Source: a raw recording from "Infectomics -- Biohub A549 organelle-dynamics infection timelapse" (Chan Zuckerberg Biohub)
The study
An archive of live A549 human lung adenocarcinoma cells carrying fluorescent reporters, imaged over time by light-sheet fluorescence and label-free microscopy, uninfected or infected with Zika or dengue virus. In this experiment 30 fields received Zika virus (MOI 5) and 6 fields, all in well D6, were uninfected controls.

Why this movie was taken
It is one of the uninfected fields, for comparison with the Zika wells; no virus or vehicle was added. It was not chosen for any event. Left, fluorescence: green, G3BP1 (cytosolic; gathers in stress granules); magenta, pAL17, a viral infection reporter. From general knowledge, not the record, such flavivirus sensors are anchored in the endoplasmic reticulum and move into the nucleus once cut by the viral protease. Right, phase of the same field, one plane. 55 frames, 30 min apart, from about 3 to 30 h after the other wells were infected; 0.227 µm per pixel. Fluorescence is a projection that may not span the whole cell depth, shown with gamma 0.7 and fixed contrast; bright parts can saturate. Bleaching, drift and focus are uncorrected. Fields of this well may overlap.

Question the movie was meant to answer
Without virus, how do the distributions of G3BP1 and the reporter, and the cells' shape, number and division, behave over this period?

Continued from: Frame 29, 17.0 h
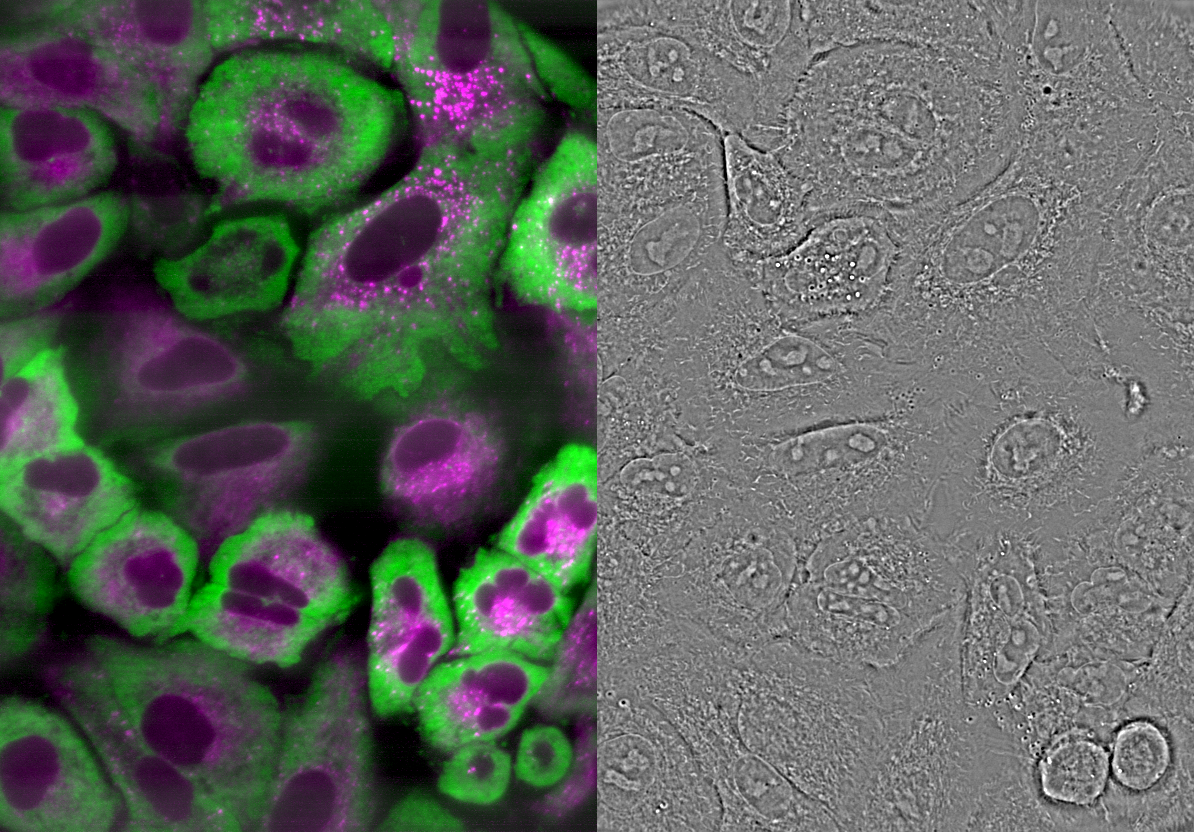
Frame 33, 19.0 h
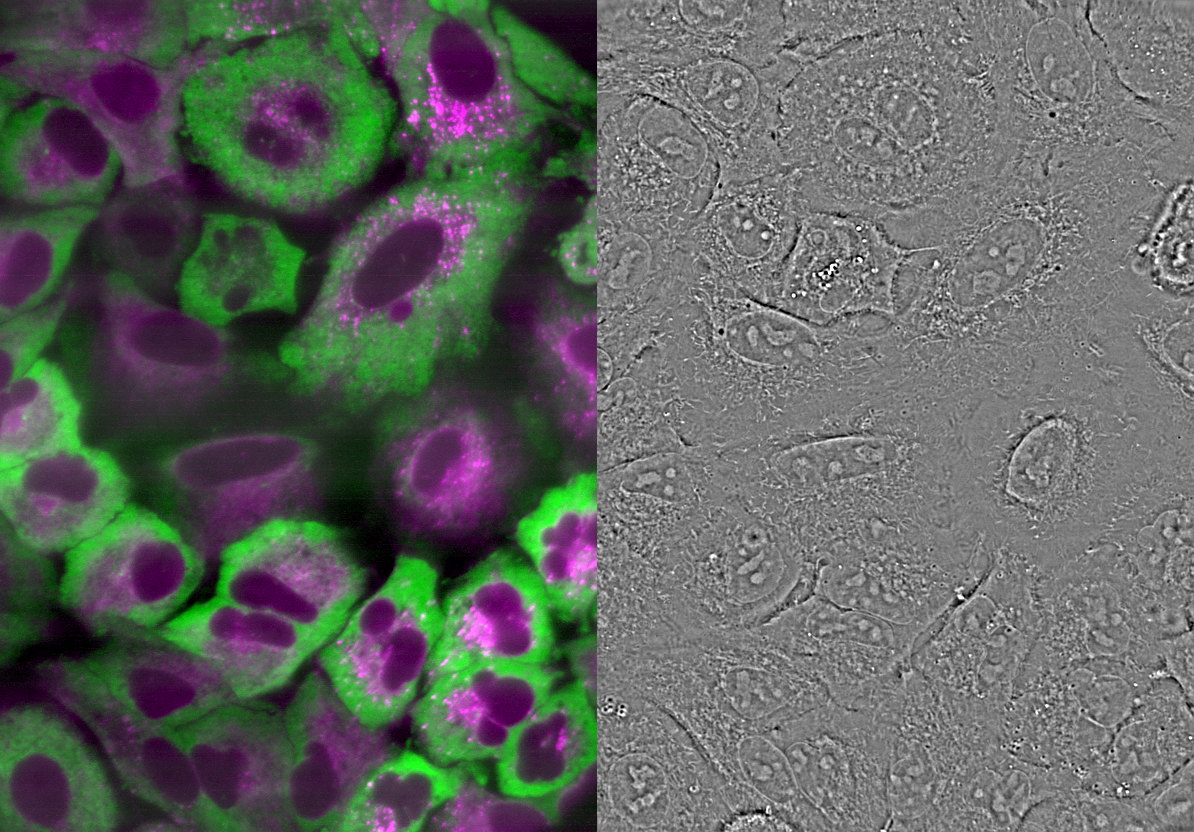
Another cell divides, now without evident nuclear abnormality beforehand. The broad lower-left cell has an intact nucleus at 17.0 h. By 17.5 h it has drawn in, leaving retraction fibres, and pAL17 surrounds a dark, G3BP1-poor centre, probably condensed chromosomes. By 18.0 h two daughters have rebuilt nuclei. The neighbouring spindle-shaped cell also retracts at 17.5 h, perhaps because shared contacts were pulled or lost, but keeps no visible mitotic form. Both sides respread, leaving only a small hole at 18.0 h that closes by 18.5 h, so mitotic gaps heal quickly here.

The daughters of the lower-right pair from 17.0 h flatten by 17.5 h, yet their nuclei are lobed or indented by 19.0 h, so one apparent plate did not restore smooth nuclei. The apposed sisters remain unresolved.

A G3BP1-rich cell at the right edge, broad with a lobed nucleus at 18.5 h, contracts abruptly by 19.0 h, with a beaded margin; mitosis or early death could explain it. No clear stress granules form elsewhere.

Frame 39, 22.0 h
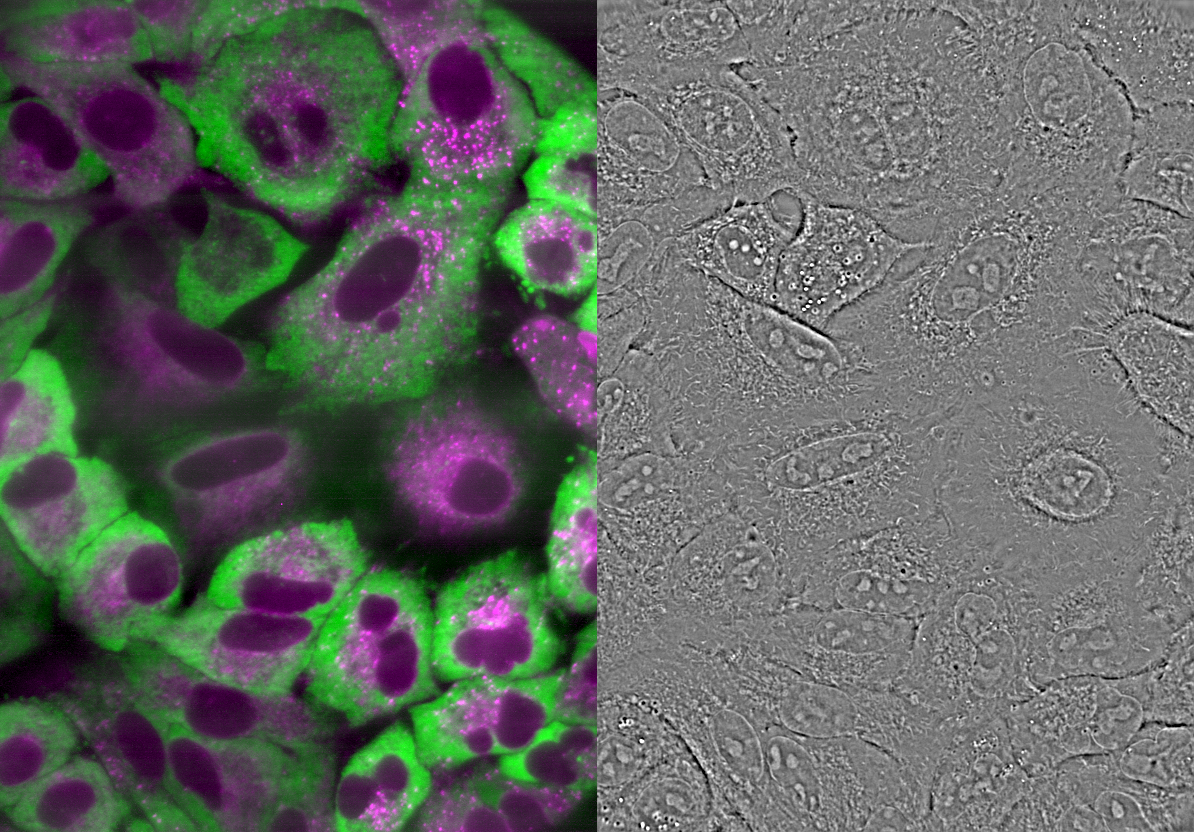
Division continues, and the contracted cell at the right edge was in mitosis, not dying: by 19.5 h two G3BP1-rich daughters occupy its place. The upper spreads, while the lower still blebs at 21.5–22.0 h and shows multiple nuclear profiles, consistent with another abnormal or slow exit. The lower-left corner cell also divides: its envelope has gone by 19.5 h, it is round with condensed chromosomes at 20.0 h and blebbing at 20.5 h, and by 21.0 h it is two daughters with single smooth nuclei that flatten. A cell at the top edge rounds up at 21.0 h and is replaced by two nuclei by 21.5 h, a further mitosis.

A pAL17-rich cell at the right edge probably enters mitosis at 22.0 h. It draws in, leaving retraction fibres, and its distinct nucleus gives way to mixed signal with scattered puncta.

The pAL17-rich cell beside the central gap does not divide. Puncta mask its nucleus at 21.0 h, but phase still shows the nuclear outline, so organelles probably shift over or under the nucleus as it moves. G3BP1 forms no clear stress granules; bead-like signal around the lower daughter fits blebs.

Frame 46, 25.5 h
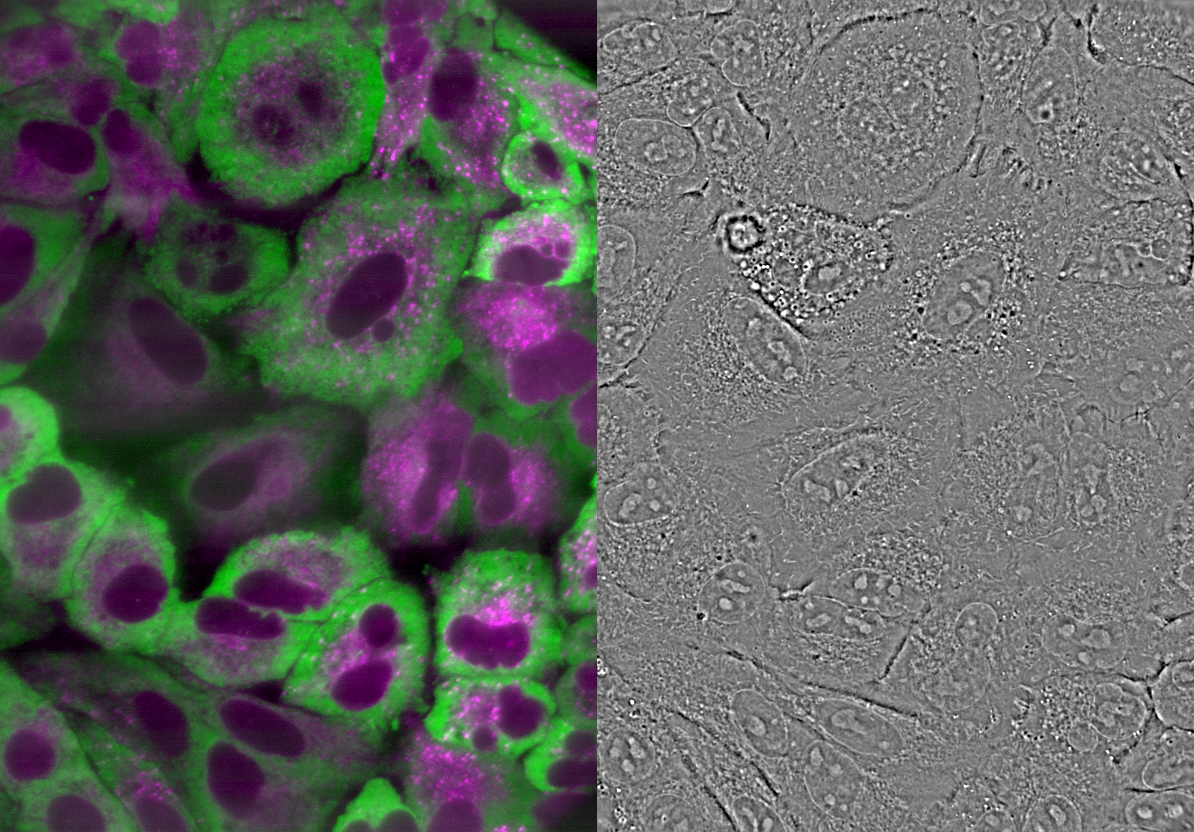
One cell dies here for the first time in this field, while three neighbours divide, so turnover without virus is not purely growth. The dim, vesicle-rich partner of the vesicle-filled cell is still flat at 23.5 h. By 24.0 h it has collapsed into a cluster of refractile blebs, and by 25.0 h it is a small compact body. The collapse thus took under about 30 min and resembles apoptosis, though the cause is unknown. Its vesicle-filled neighbour spreads around the remnant; engulfment is possible but unproven.

The pAL17-rich cell beside the central gap does divide after all: its smooth nucleus is intact at 22.5 h, chromosomes are condensed at 23.0 h, and two daughters have nuclei by 24.0 h. Born in the division of 4.5–5.0 h, it ran a cycle of about 18 h. Its daughters' nuclei become elongated and indented, so nuclear irregularity can arise from a smooth-nucleus parent. An upper-left cell also divides. The right-edge mitosis is confirmed by re-formed, lobed nuclei. Their diffuse pAL17 is no stronger than in the mother's nucleus, so division did not load the nuclei with reporter. No clear stress granules form, even in the dying cell's neighbours.

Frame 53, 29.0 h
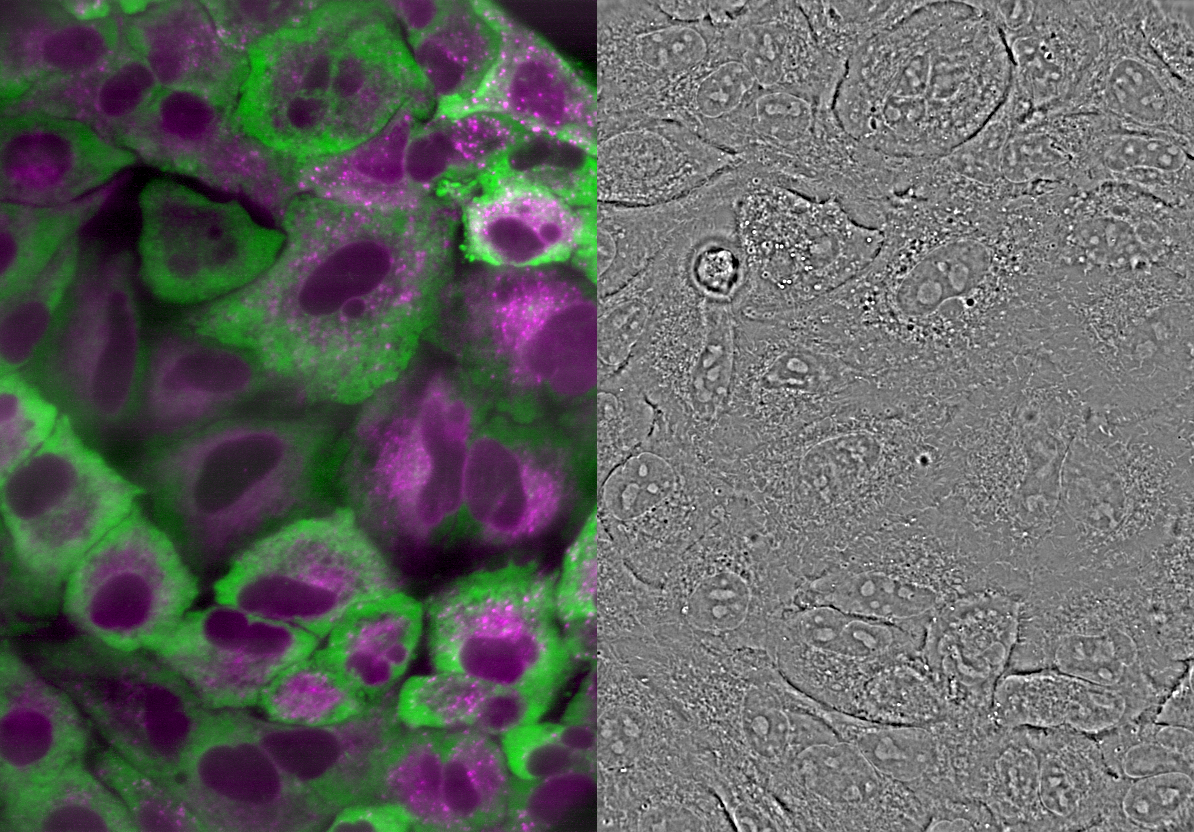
Five cells pass through mitosis, so the crowded uninfected population still cycles at 29 h, but one division probably fails late. The large multinucleate cell at the top loses its G3BP1-excluding nuclear profiles by 26.5 h and contracts into a sphere by 27.0 h. From 27.5 to 28.5 h a continuous boundary, dark in G3BP1 and sharp in phase, divides it into two nucleated halves. By 29.0 h the boundary is gone and the nuclei lie grouped within one outline. A furrow that ingressed and then regressed fits best and would raise ploidy; slippage without a furrow does not fit, though one daughter overlapping the other is not excluded.

The dim central cell instead divides normally, with a dark chromosome patch at 27.0 h and two nucleated daughters by 27.5 h, about 19.5 h after its own birth. The pAL17-rich cells at upper right and lower right also divide. The lower cell with several nuclear profiles, a daughter of the binucleate cell that divided at 9.0–9.5 h, re-enters mitosis after about 18 h, so its abnormal nuclei did not arrest it. It yields two blebbing daughters, one again with several profiles.

The dead cell's remnant stays compact and discrete outside its vesicle-filled neighbour, weakening the engulfment idea. G3BP1 forms no clear stress granules; beads bordering bright right-hand cells are probably blebs or retraction remnants.

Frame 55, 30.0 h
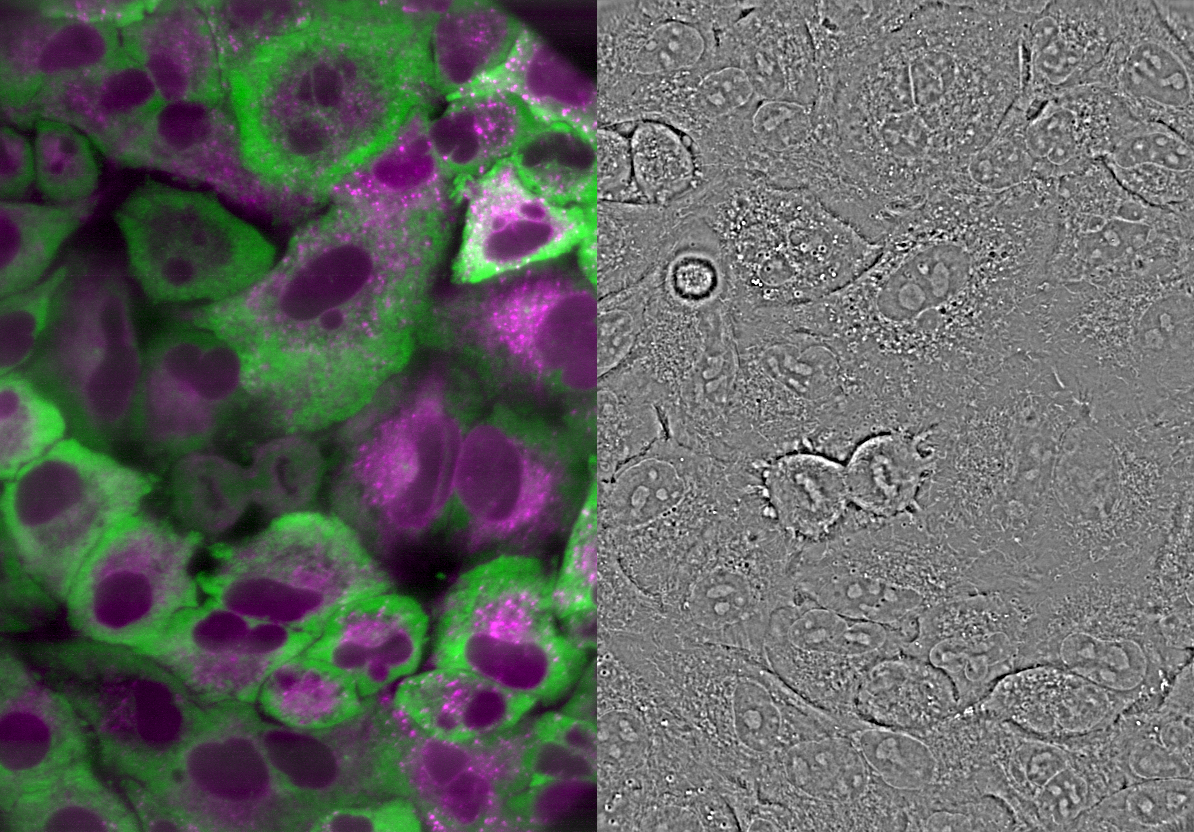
Two more cells divide at the end of the series, so the uninfected population still cycles at 30 h despite crowding. A dim, flat central cell has an intact smooth nucleus at 29.0 h; by 29.5 h it has drawn in and its envelope is gone. By 30.0 h its furrow is deep, and each half holds a bar of segregated chromosomes that excludes G3BP1 and pAL17, so this is late anaphase or telophase. It was born at 7.5 h, so its cycle took about 22 h, some 2.5 h longer than that of its sister, which divided at 27.0 h. The left-edge cell rounds by 29.5 h and is two nucleated daughters by 30.0 h.

The nucleus of one of that sister's daughters goes from oval to notched between 29.5 and 30.0 h, so nuclear shape can change within interphase, probably by cytoskeletal or organelle indentation; its recent division may still contribute. The bright upper-right cell spreads into a polygon and loses most of its marginal beads, favouring blebs or retraction remnants, but keeps several nuclear profiles. The large upper cell flattens with its nuclei still grouped and no partition returning in its G3BP1, supporting furrow regression. No clear stress granules form.

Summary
These uninfected A549 cells grow, migrate and divide until they fill most of the open substrate. At least twenty mitoses occur, from 4.5 h to 30.0 h, some at the field edges. In each, the cell draws in, its envelope breaks down and the cytoplasmic and nuclear pools mix; most cells then split and rebuild nuclei within about an hour. Four cells can be followed from birth to their next mitosis, and their cycles last about 18, 18, 19.5 and 22 h. At 15.0 h one cell shows a metaphase plate that excludes both reporters, and at 30.0 h another is in late anaphase or telophase.

Outcomes vary. Smooth-nucleus daughters usually respread quickly. The binucleate cell that divided at 9.0–9.5 h gave daughters that blebbed for about two hours and kept several nuclear profiles. The large upper cell rounded by 27.0 h and was split by a clear boundary from 27.5 to 28.5 h, which had vanished by 29.0 h. One vesicle-rich cell died at 23.5–24.0 h, apparently by apoptosis, leaving a compact remnant still present at 30.0 h. G3BP1 stays dispersed throughout, while pAL17 puncta scatter in mitosis and regroup beside new nuclei.

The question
The movie answers it well for distribution and less well for number. G3BP1 remains cytosolic, varies greatly between cells and forms no clear stress granules in any frame. Zika fields of the same plate, imaged identically, do show obvious G3BP1 granules, so granules of that size would have been seen; those lasting under 30 min or lying outside the projection could be missed. pAL17 keeps perinuclear puncta plus faint nuclear signal. The typical nucleus stays at about 0.7–0.85 of the surrounding cytoplasm from 3.0 h to 30.0 h with no sustained rise, whereas some nuclei in the Zika fields reach several times their cytoplasm. Faint nuclear signal alone therefore does not report infection, but nuclear signal well above cytoplasm probably does. Field-wide brightness steps near 8.5 and 17.5 h are not biological.

Cell number clearly increases through division (10.0, 15.0 and 30.0 h), though migration contributes and prevents an exact rate. Cells become more crowded and often more compact, with rounding and blebbing confined mainly to mitosis. One field cannot give the whole well's average.

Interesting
First, nuclear abnormality often persists through division without stopping the cycle. A multi-profile daughter born at 9.5 h divided again about 18 h later and gave another multi-profile daughter. In bronchial epithelial cells, binucleate cells produce aneuploid daughters by multipolar or bipolar division (PMC5355243). I am fairly confident of the persistence but unsure of the cause, because a nucleus also became notched within interphase at 29.5–30.0 h. Live chromatin, lamin and tubulin labels with lineage tracking would separate missegregation from indentation.

Second, the large upper cell probably failed cytokinesis by furrow regression (27.5–29.0 h), which would raise its ploidy and offers a route to the binucleate cells here. Confidence is moderate, since one daughter could overlap the other. Membrane and chromatin labels at five-minute intervals would decide.

Third, mitotic mixing of pools does not obviously load new nuclei with pAL17: in the divisions of 7.5 and 23.0 h, daughter nuclei held about the mother's level. Confidence is moderate, because out-of-focus light contributes. Confocal nuclear-to-cytoplasmic ratios across division, with a cleavage-resistant reporter, would test whether division can give false positives in infected wells.

